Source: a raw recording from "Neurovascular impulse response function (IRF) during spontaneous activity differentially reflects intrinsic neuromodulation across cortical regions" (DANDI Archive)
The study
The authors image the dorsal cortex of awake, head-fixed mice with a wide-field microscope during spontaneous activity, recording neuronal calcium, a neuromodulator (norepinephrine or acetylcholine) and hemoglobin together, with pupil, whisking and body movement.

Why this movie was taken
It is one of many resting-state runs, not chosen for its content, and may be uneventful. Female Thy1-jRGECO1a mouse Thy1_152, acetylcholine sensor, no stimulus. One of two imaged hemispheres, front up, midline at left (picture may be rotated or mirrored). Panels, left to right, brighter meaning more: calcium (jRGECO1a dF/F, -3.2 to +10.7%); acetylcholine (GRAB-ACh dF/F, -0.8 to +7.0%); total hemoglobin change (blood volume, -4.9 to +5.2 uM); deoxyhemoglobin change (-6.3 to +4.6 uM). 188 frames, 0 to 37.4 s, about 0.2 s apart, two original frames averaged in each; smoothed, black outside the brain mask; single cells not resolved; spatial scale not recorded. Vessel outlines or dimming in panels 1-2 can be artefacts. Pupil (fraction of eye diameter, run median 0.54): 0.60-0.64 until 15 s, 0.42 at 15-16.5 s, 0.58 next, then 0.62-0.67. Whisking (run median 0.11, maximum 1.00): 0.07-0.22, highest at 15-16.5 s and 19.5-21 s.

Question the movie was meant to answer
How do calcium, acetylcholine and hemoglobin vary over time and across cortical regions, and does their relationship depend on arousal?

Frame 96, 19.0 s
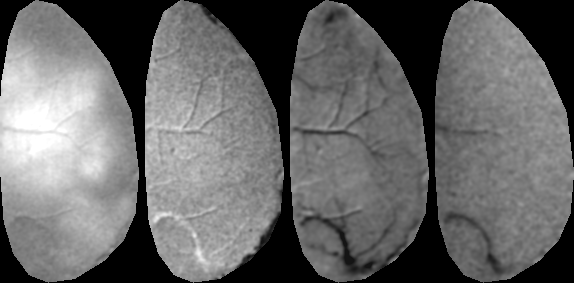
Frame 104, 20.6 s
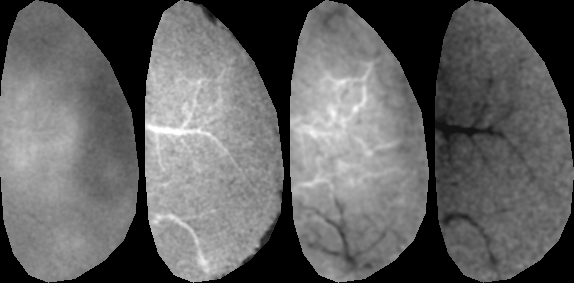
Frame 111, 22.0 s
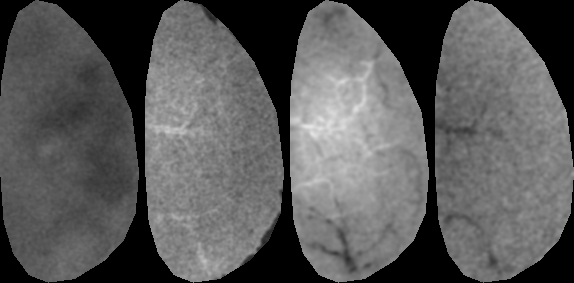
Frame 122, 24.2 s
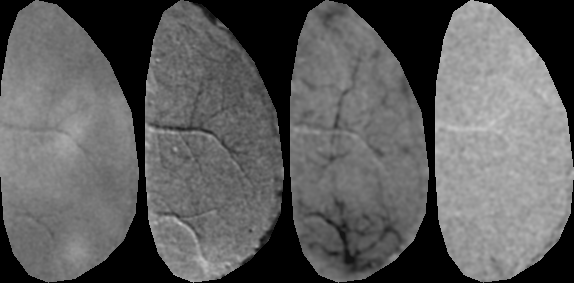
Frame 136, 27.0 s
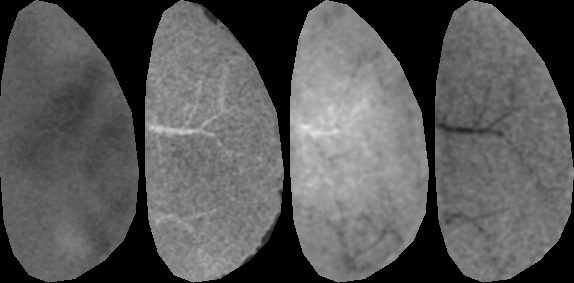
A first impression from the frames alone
A posterior vessel tree empties abruptly as bursts begin, and stays emptied while central vessels fill. Seen: the tree loses hemoglobin sharply near 18.8-19.2 s and 28.8-29.0 s, within about 0.2 s of calcium surges and before central vessels fill. At 20.2 s it is still dark while the anterior loop and central tissue are full. Most of its branches have no deoxyhemoglobin counterpart, and a separate curved vein lies beside it. The tree is also low with less whisking, at 0-2, 10.6 and 12.8 s, so movement onset is not the only trigger. Known: the skull limits total volume, and draining or meningeal vessels are reported to lose blood at movement onset. Inference: a compliant vessel compartment may give up volume before cortical arteries dilate, or a pressure change or central command may act on both.

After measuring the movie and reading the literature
Back-of-brain surface vessels dip as cortex activates
In one awake mouse, a branching set of vessels at the back of the cortex abruptly lost blood signal around 10 of 13 rises in brain activity, probably because soft surface veins briefly empty during arousal or small movements, although the cause was not measured and the same was not reliably seen in the other recordings.

Active cortex normally gains blood about a second later. In this clip a branching vessel at the back of the hemisphere abruptly loses hemoglobin near the start of many such events. What was not testable comes first: there is no pressure trace, no fine movement trace and no vessel depth, so cause and vessel type are inference. Two tests went against the first reading. The trunk falls before the centre fills in only 6 of 13 events, and in another run of this mouse the fall is not reliable (5 of 9, p 0.36).

What is seen: at 18.8 s and 28.8 s the trunk darkens within one 0.2 s frame as calcium rises steeply. Across the clip it falls in 10 of 13 usable calcium rises, by 0.45 uM beyond its surround (p 0.006); 10 of 12 abrupt drops come with a calcium rise, against a base rate of 33%. At stricter event thresholds the direction holds but p is 0.058 and 0.093. Motion patterns explain 5% or less of the picture at 18.8 and 29.0 s, where the vessel pattern explains about 70%. Frame averaging limits timing and clipping understates depth; neither should make a vessel-shaped loss, though tilt is not excluded.

Corrections: the tree flickers rather than staying empty, and in the second burst regains blood with the centre, peaking at 31.2 s. The loss is field-wide, and the central draining vein shares it. The trunk largely overlies the curved deoxyhemoglobin vein and its fast changes carry about 30% deoxyhemoglobin, suggesting venous blood. Side branches barely follow.

In the second run the tree is full while the pupil is small and empties at its two largest calcium rises as the pupil enlarges. One other mouse shows a similar loss in an anterior vein, in an averaged map only; three others show no clear case.

The best explanation is that large draining or meningeal veins lose volume with arousal or small movements that also raise calcium; speed and flicker suggest squeezing by pressure, untested here. The kind of event is known: PMC11931294 reports early hemoglobin loss in draining and meningeal veins at locomotion onset and discusses compression, and PMC4181491 reports dural constriction in running. Left as new is the simultaneous calcium, in one clip of one mouse. The source paper was not found. This is a modest new case of a known kind, useful mainly as a caution that early total hemoglobin dips may include superficial veins.

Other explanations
1. Brain motion, tilt or defocus (0.2). For: motion indices jump at 19.0-19.4, 25.8-26.0 and 29.2 s; posterior-edge signal follows trunk contrast (r 0.74; the edge includes the trunk base, so ambiguous). Against: low motion-only R2, no relation to acetylcholine-panel sharpness (r -0.06) or trunk contrast in that panel frame to frame (r -0.05). Tilt is not excluded.
2. Active dural or venous constriction (0.12). For: dural constriction in locomotion is known (PMC4181491); tonic emptying with larger pupil. Against: 0.2 s steps and flicker.
3. Displacement by filling elsewhere in a closed cranium (0.05). Against: the fall is often not preceded by central filling, and central tissue falls too.
4. Calcium fluorescence leaking into total Hb (0.03). Against: vessel-shaped; event map does not match the calcium map (r -0.16).
5. Chance pairing or choice of events (0.05). Against: p 0.006 and converse p <0.001. For: one clip; significance fades at stricter thresholds.

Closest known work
PMC11931294 (opened), nearest. Same: awake mice, total Hb imaging, rapid early loss in large draining and meningeal veins, before cortical vessels fill; pressure compression and 'space-saving' discussed. Differs: aligned to locomotion, no neural recording (simultaneous calcium named as future work), barrel-cortex window. Left as new: alignment to calcium in 13 events of one clip, and a posterior tree with a field-wide dip.
PMC4181491 (opened): most dural vessels constrict while pial vessels dilate in locomotion; two-photon, no calcium.
PMC4922613 (passages): global cortical hemodynamics follow pupil; no vein loss in the passages read.
PMC7758068 (abstract only): blood volume depends on arousal state.

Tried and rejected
- Whole-tree contrast: dilutes the trunk. The trunk mask came from the first 12 frames, which include an early calcium rise not counted among the 13.
- Continuous cross-correlation: null.
- Whisking and pupil bins, main clip: null.
- Motion regression: removes little.
- Tree-template amplitude at 7 events: same direction, weak (-0.14, p 0.023).
- Order of trunk fall and central rise: not consistent, 6 of 13.
- Stricter thresholds: direction kept, p 0.058 and 0.093.
- Same test in the second run: null over 9 events.
- Central minus near tissue at onset: no difference (-0.05, p 0.34).
- My first report said 14 events; 13 were usable.

